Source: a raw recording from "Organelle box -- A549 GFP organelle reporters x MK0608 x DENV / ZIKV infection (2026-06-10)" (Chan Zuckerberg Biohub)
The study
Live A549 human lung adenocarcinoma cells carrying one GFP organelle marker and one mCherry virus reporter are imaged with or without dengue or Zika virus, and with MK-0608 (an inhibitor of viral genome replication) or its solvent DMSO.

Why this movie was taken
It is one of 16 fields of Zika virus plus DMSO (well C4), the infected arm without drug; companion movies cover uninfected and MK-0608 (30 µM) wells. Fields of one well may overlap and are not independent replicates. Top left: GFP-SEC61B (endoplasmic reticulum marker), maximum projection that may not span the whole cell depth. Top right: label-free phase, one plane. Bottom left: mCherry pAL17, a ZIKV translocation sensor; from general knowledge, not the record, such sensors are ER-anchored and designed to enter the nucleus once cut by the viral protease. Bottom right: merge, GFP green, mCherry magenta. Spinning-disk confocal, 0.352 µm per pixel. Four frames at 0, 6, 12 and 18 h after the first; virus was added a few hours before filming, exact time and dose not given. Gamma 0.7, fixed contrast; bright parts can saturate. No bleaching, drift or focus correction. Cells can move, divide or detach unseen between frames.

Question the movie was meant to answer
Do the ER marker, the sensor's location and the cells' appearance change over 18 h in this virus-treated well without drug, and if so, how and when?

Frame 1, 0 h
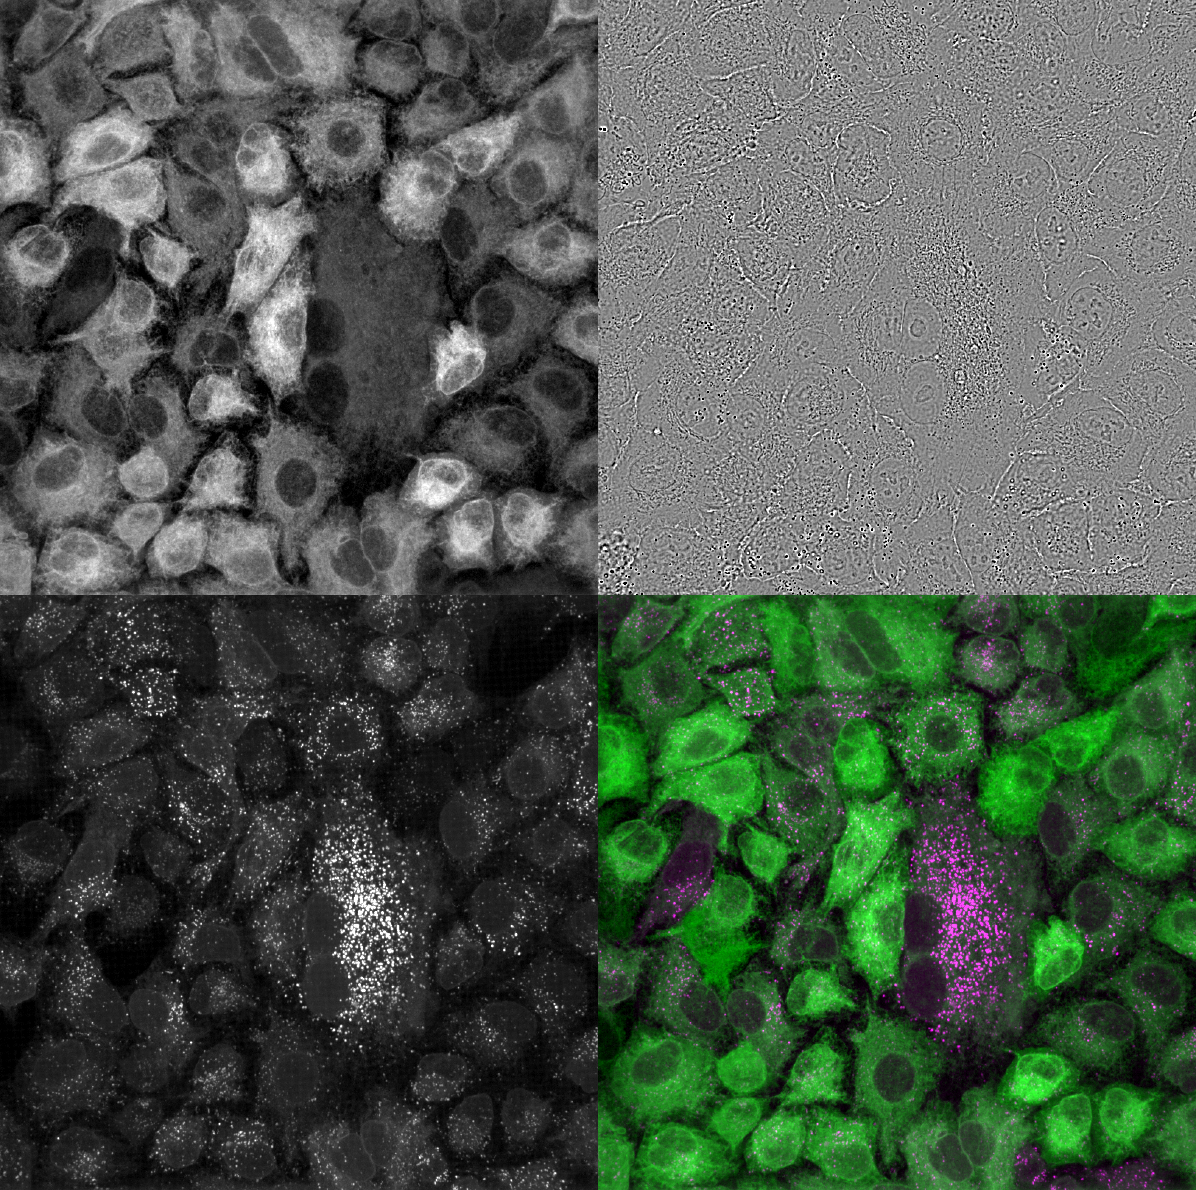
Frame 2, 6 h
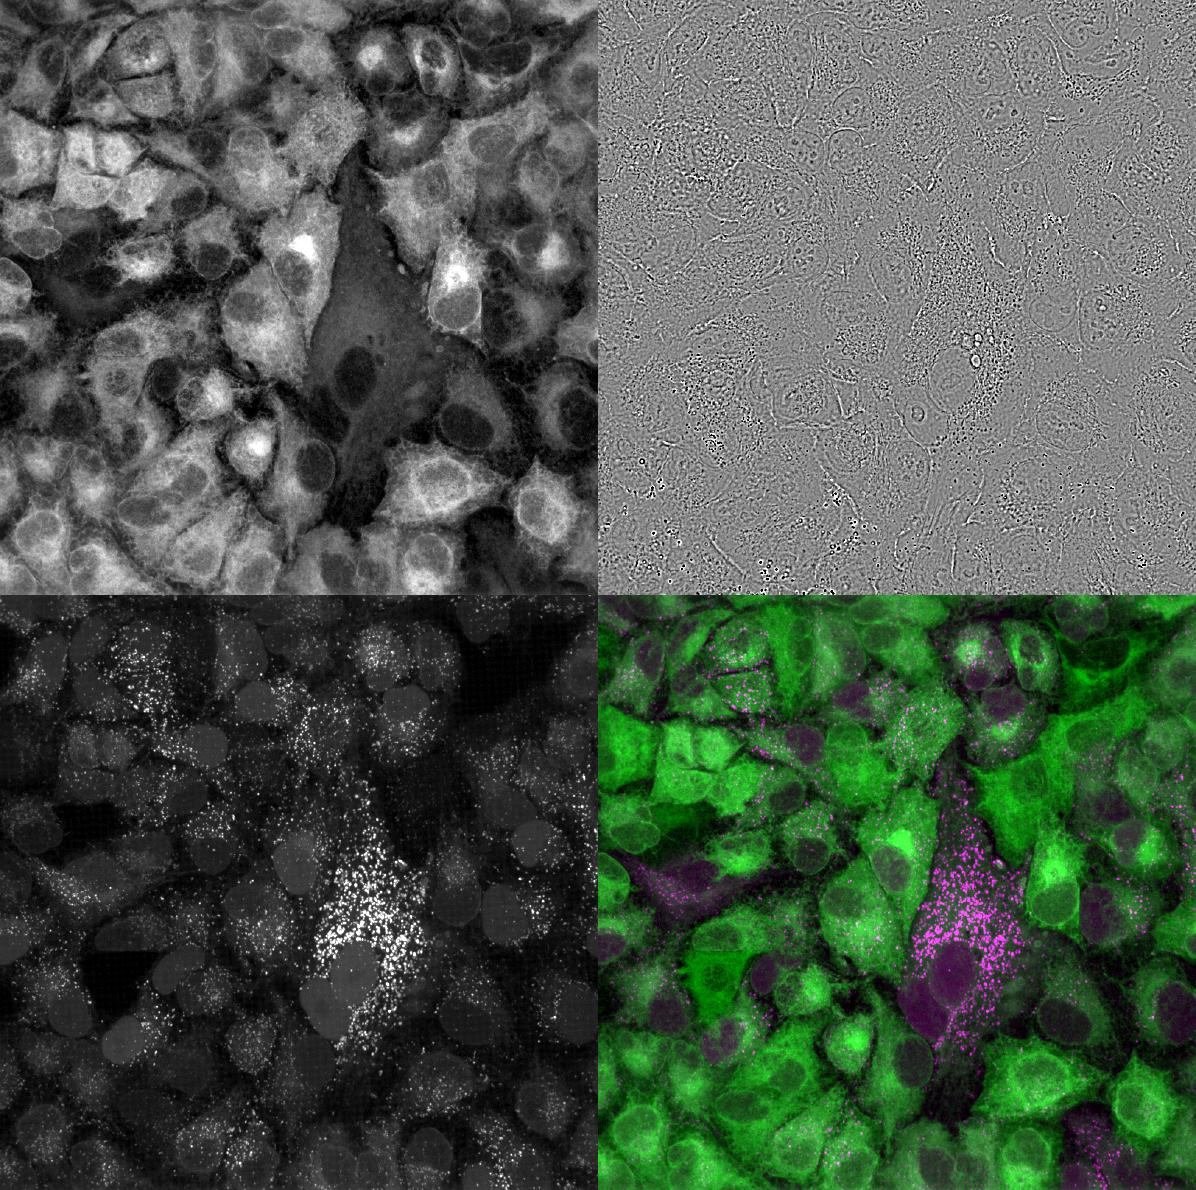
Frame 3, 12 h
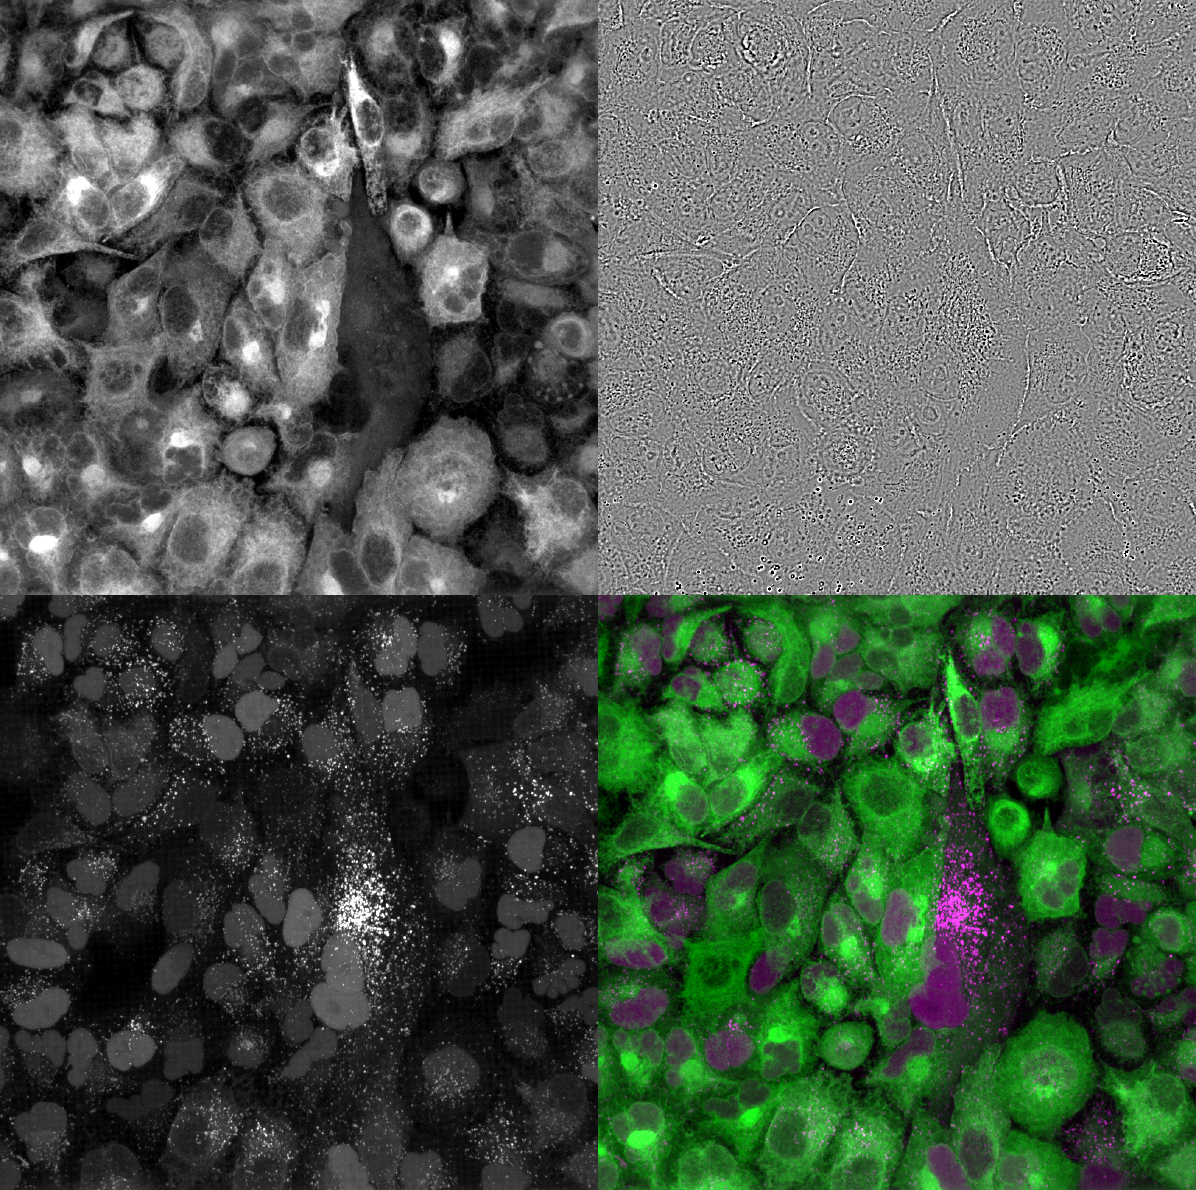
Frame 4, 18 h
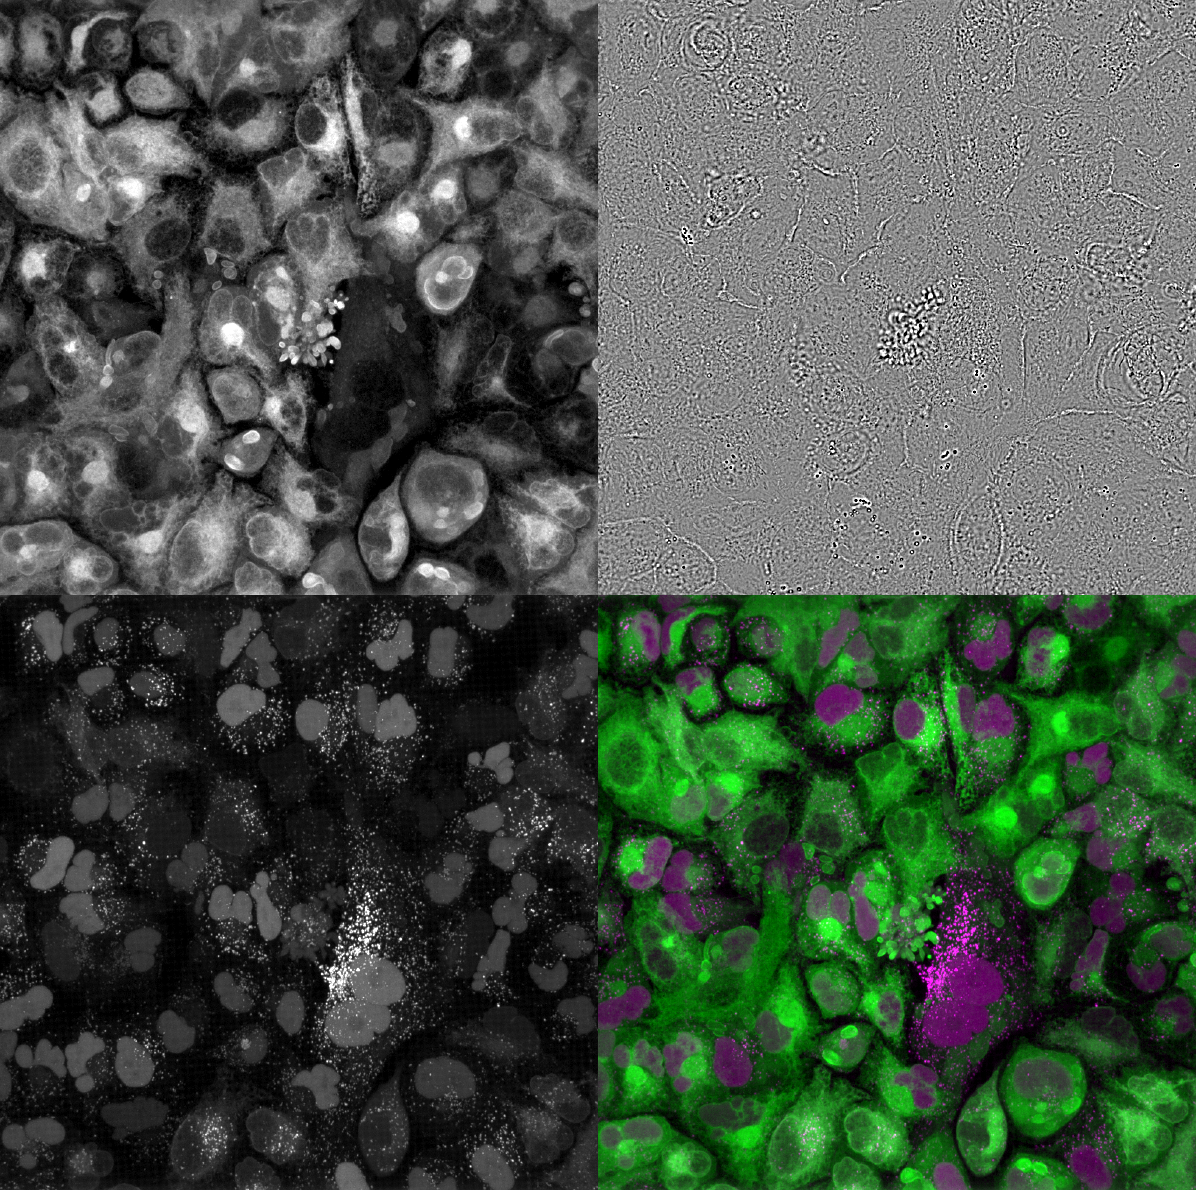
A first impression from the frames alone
Position-matched cells seem to pass from a ragged perinuclear ER mass or rounding to a smooth outline with rimmed SEC61B bodies. Seen: at one position a compact bright cell at 0 h has an ER cap on one side of its nucleus at 6 h, a spiky edge with irregular ER masses at 12 h, and a smooth oval outline with several rimmed SEC61B bodies at 18 h. Two other cells at nearly constant positions (a large, fringed spread cell and an already rounded cell at 12 h) are also smooth with bright bodies at 18 h. Inference: the smooth form may be a late stage entered within 6 h, with loss of peripheral ER and adhesions, and not a separate cell type. The notes describe the end state but not this per-cell path. Cell identity rests only on position across 6 h gaps.

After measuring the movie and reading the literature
Lacy ER turns smooth, then edge bodies appear
In one Zika-infected well, 12 of 24 hand-picked late cells could be matched by position to a cell 6 h earlier that lacked their bright ER-marked bodies, but in the first reader's main example the "rimmed bodies" are mostly the outline of a lobed nucleus.

What could not be tested comes first: with 6 h gaps and no depth stack, cell identity, adhesion loss, death and the origin of the bodies remain open, and loss of network texture was judged by eye because the texture measurements failed or gave no ordered fall.

The ER marker in this Zika-infected field changes from a lacy network at 0 h to juxtanuclear bright masses at 6-12 h, and by 18 h some cells have a smooth outline with bright ER-marked bodies.

The first reader's main example needs correction. It moved about 24 µm between 0 and 6 h, so it was not at one position. At 18 h 75% of its bright GFP ridges lie within 3 pixels of the contour of a lobed, sensor-filled nucleus, against 26% of cell pixels. Its rimmed bodies are mainly nuclear envelope.

The large cell below is better evidence: it stays in place, its outline sharpens at 18 h (0.090 to 0.289) and its bodies are outside the nucleus. The rounded cell also has bodies outside the nucleus, and a round cell with an ER mass lies at its position at 6 h.

I then traced back 24 cells picked at 18 h in three fields of the same well. Twelve matched by position to a 12 h cell lacking those bodies, or with them not yet at the edge; twelve did not support the path. Eleven of the twelve had an ER mass at 12 h and nine had nuclear sensor; two had almost no sensor signal. Selection and scoring were unblinded, so this is not a frequency.

A body counter that also marks knots, blebs and nuclear rims rises from 35, 27 and 10 to 83, 114 and 75 in the untreated Zika fields and falls to 13 in each uninfected field; with MK-0608 it reaches 34. Many MK-0608 cells have nuclear sensor by 18 h, so that field is not free of infection. One uninfected cell was round and smooth with bright bodies at 0 h, so the form alone does not prove infection.

Late cytopathic ER remodelling in single cells explains this best (about 70%). Cell rounding in a maximum projection could produce part of the smoothness and the apparent edge position of bodies, though not easily the discrete bodies themselves.

The nearest paper opened shows live ER convergence into a perinuclear mass in Zika infection; a late ER-vacuole stage is also known (original not opened). What is left as new is the smooth form with edge bodies, not found in the passages read. The record has no paper.

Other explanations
1. Different cells moved in. For: A's 24 µm shift at 0-6 h; several of the 24 picked cells had no convincing match. Against: B and C4_7 cell 1 hold position in all frames. About 15% overall; 25-30% for A at 0-6 h.
2. Projection and rounding: a taller cell in a maximum projection can look smooth and sharp-edged, and bodies above or below can look peripheral. Likely contributes to smoothness (about 40% as a contributor); does not by itself make discrete bright bodies, but their place in depth is untestable.
3. Lobed nucleus mistaken for bodies. Main account for A's rims (about 90%) and seen in some C4_13 cells, where sensor fills the round bodies; rejected for B and C.
4. General dying, detaching or dividing cells. One uninfected example keeps it open for single cells; field counts argue against it as the whole account (about 15%).
5. Display or drift artefact: <5%; contrast fixed, saturation <=0.4%, small drift.

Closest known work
Nearest: PMC10754076 (opened, passages): live super-resolution of ZIKV-infected HeLa ER; sparser network and clusters converging into a perinuclear main compartment by about 28-32 hpi. Same: path within cells to a juxtanuclear ER mass. Left as new: the later smooth form with edge bodies, not mentioned in the passages read.
PMC7708840 (opened, passages): 3D STED, Sec61β-GFP, ZIKV; dense crescent of central ER. Same marker and mass; no later smooth form in the passages read.
PMC9640912 (opened, passages): live DENV reporter; nuclear sensor rises with perinuclear ER signal. Same sensor principle; no late smooth stage in the passages read.
PMC6971992 (opened, passages): review citing time-lapse of ER-derived vacuoles and paraptosis-like death (Monel 2017, EMBO J; not opened). Same: late ER-based cytopathic stage; differs: vacuoles, whereas bodies here are GFP-filled or rimmed. The original may show related forms.
PMC7508361 (opened, passages): infected myoblasts, nuclear alterations and vacuolation by EM at 48 h; fixed cells.

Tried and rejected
A fine-texture map intended to segment smooth cells found none in any frame, including frame 4 where smooth cells are visible; it failed its positive control and is not used. Fine texture per cell did not fall in order in A (0.109, 0.081, 0.082, 0.111) or B (0.111, 0.082, 0.055, 0.081); so loss of network texture rests on the eye. A first body counter had a high background in mocks; the stricter one is reported with its false marks. Otsu-mask radial GFP profile in A showed no peak; a half-level contour did localise the ridges. My statement in the first draft that C has no matched precursor was wrong for 6 h: the crop was off-centre. Phase does not show the bodies clearly.

